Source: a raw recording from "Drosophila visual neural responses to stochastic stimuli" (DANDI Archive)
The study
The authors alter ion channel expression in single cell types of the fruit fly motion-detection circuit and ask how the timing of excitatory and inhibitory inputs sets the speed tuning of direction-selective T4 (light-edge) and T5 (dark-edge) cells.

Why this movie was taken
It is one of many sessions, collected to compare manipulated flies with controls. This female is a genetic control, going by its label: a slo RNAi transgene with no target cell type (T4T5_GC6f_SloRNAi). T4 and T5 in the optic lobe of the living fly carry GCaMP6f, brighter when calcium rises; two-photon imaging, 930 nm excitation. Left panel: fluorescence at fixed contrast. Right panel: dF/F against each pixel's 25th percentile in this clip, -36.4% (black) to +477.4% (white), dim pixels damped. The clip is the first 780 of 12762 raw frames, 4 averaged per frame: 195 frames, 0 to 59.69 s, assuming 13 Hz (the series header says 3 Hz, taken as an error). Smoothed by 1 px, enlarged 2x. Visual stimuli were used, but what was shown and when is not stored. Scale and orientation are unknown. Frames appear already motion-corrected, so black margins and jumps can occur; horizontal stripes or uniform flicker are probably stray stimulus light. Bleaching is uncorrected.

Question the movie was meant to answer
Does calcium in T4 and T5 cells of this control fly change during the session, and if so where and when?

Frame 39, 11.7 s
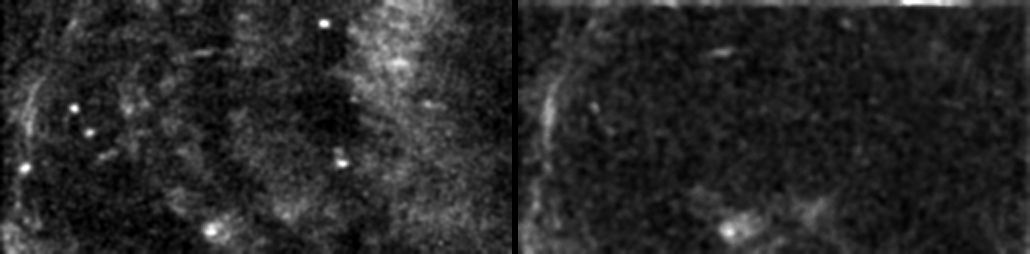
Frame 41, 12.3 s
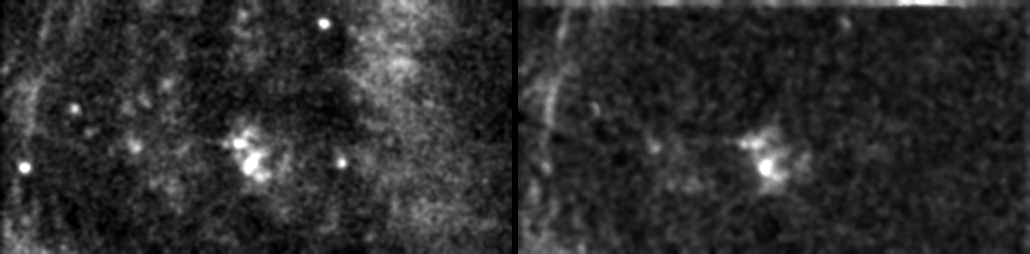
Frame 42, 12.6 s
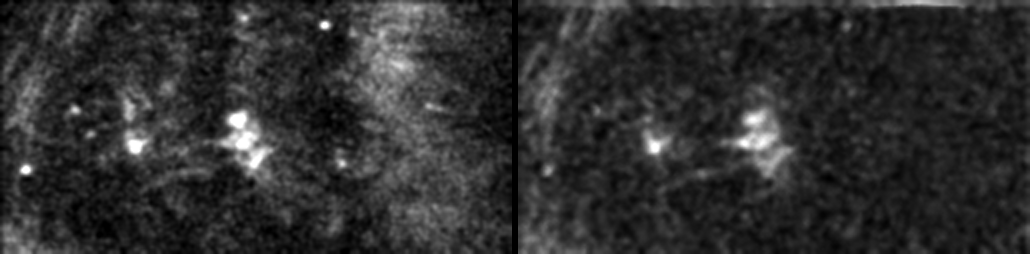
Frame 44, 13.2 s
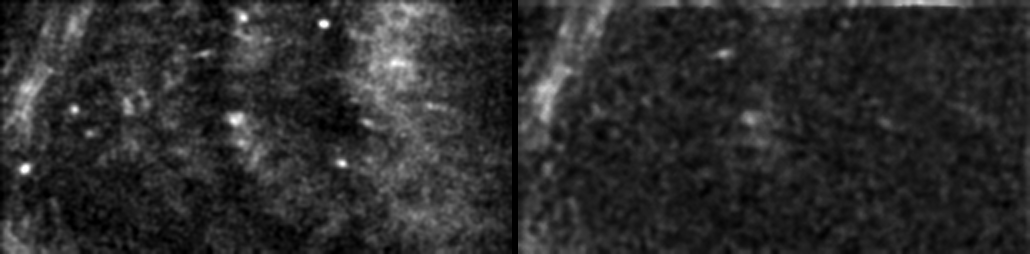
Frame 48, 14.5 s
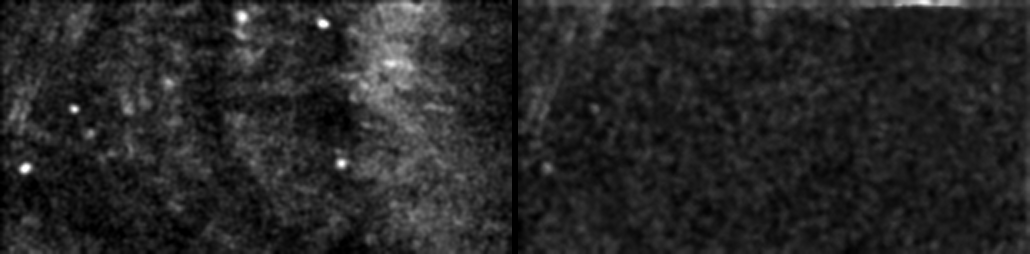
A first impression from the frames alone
The same lobes respond strongly during sweeps in opposite directions. Seen: lobes active at 12.0-12.6 s lie in activity moving toward the top edge; mostly the same place is intense at 34.2 s, when activity then passes to the lower end, away from the top. Established: each T4/T5 subtype prefers one of four directions. Inference: one single-direction layer should not respond strongly both ways, so this place may mix subtypes or cell types (as in a dendritic layer), or the imaged order may not equal stimulus direction, for example for an oblique edge.

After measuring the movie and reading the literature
One patch answers edges sweeping both ways
In one fly, about half of a small patch of motion-sensing nerve fibres lit up about equally during two waves that crossed it in opposite directions, most likely because fibres preferring different directions are blurred together in the image, although the cause was not tested.

First, what is missing: the stimulus log, tuning in eight directions, raw-rate frames, cell labels and a second presentation of either sweep. The cause is therefore untested, and the claim covers one patch in one fly, with one event each way.

Each T4 and T5 subtype prefers one direction, and their endings are sorted by direction into layers (established). A place answering strongly to opposite sweeps needs explaining.

The observation holds, for about half the patch. Activity climbs from y=113 to 63 at frames 39-43 and descends from y=60 to 115 at frames 110-114. Row by row the order is reversed (rho -0.90). Of 52 responding tiles, 30 have a direction index below 1/3, 15 prefer the first sweep and 7 the second; only 16 pass 150% both times. The fine pattern is shared (0.51, at most 0.29 after shifting one map), also without extra smoothing, in single frames and in the left-panel fluorescence. Drift is under 1 px.

The stimulus can be partly inferred. Background light rises and falls twice in four movies. The bright sweep reverses at nearly the same frames in two of five other flies, and summed passage times are nearly constant in all three, as expected if one edge went one way and then back. Several results do not fit a simple single edge. The second event spreads the other way above the gap. The dark reversal is poor in this fly (rho -0.17). One lobe at (72,145) responds early after each brightening, at frames 29, 108 and 184. Opposite stimulus direction is thus likely, not shown.

The most probable reason is ordinary: processes of differently tuned cells fall in one pixel. Dendrites of the subtypes overlap densely and layers of opposite preference touch. Optical blur, 1 px smoothing and four-frame averaging would add to such mixing. Cells preferring another axis, or weakly selective ones, would look the same. I first argued that polarity decides which pixels respond; results in the upper strip, the left-panel fluorescence and rec_15982497 contradict this, so I drop it.

Strong sharing with a proven reversal was found in none of the five other movies: weak in rec_15983282, absent for the dark pair in rec_15982976, and without reversal in rec_15982497. The nearest paper opened, PMC5582866, gives an index of about 0.8 inside single axon layers. The contrast argues against a clean single-direction layer here, not for a new cell property. The source paper could not be opened. The finding is real, local and expected.

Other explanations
1. Imaged order is not stimulus direction (oblique or expanding edge), about 12%. For: above the gap, activity at frames 109-115 spreads the other way, so the second event locally diverges. Against: single reversed fronts in two other flies and the constant timing sums. Not excluded.

2. Response to screen brightening regardless of direction, about 5%. For: the (72,145) lobe behaves so at frames 29, 108 and 184. Against for the shared lobes: they are crossed in order and give only 16-23% at frames 104-109 and 27-36 at (82,124).

3. Data handling. Drift, splicing or shared baseline under dF/F, about 3%: shift under 1 px, and the result holds in the left panel. But optical blur, 1 px smoothing and averaging of 4 raw frames (0.31 s) could merge neighbouring cells into one pixel; that is form (a) of the explanation, not excluded. The 60 s excerpt gives one event per direction.

4. A direction-blind single T4 ending, about 5%, contained in (b).

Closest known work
Nearest, PMC5582866 (opened): pixel-by-pixel direction index in known lobula plate layers, about 0.8 for gratings and for ON and OFF edges (3 flies for edges). Same: T4/T5 calcium, opposite directions. Differs: here the layer is unidentified and 30 of 52 tiles fall below 1/3. Left as new: only that this one patch mixes directions, which known anatomy predicts.

PMC7069908 (opened): review; four subtypes per column, adjacent axon layers with opposite directions, T4 for ON and T5 for OFF.
PMC12724164 (opened): dendrites overlap densely; anatomy only.
PMC8769539 (opened): six tuning classes in axon endings; layer B classes along two opposite axes.
PMC5737883 (opened): T4 or T5 dendrites isolated by labelling mainly one layer's cells.
PMC5047565 (opened): separate layers activated by four directions.

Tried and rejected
Pixel separation of the two events, the first reader's refutation: not found.

'The whole patch is shared': rejected, 22 of 52 tiles prefer one sweep.

'Polarity rather than direction decides which pixels respond', my earlier stronger wording: withdrawn. In the main right strip the same-polarity pairs do correlate (0.51, 0.53) and same-direction pairs do not (0.12, 0.10), but other measurements go against it. Dark A with light B reaches 0.36 in the left-panel fluorescence (null max 0.29). In the upper strip light A with dark A is 0.31 (null max 0.27), above the bright pair at 0.14. In rec_15982497 light A with dark A is 0.51, dark A with light B 0.45, and the dark pair is 0.00.

Left strip: bright pair 0.38 (null max 0.31), dark pair 0.18 (0.23).

Is the lobe of frames 106-109 part of the first sweep? No (fine-map r=-0.12).

Repeat in the clip: the sequence recurs after about 156 frames, but the clip ends first.

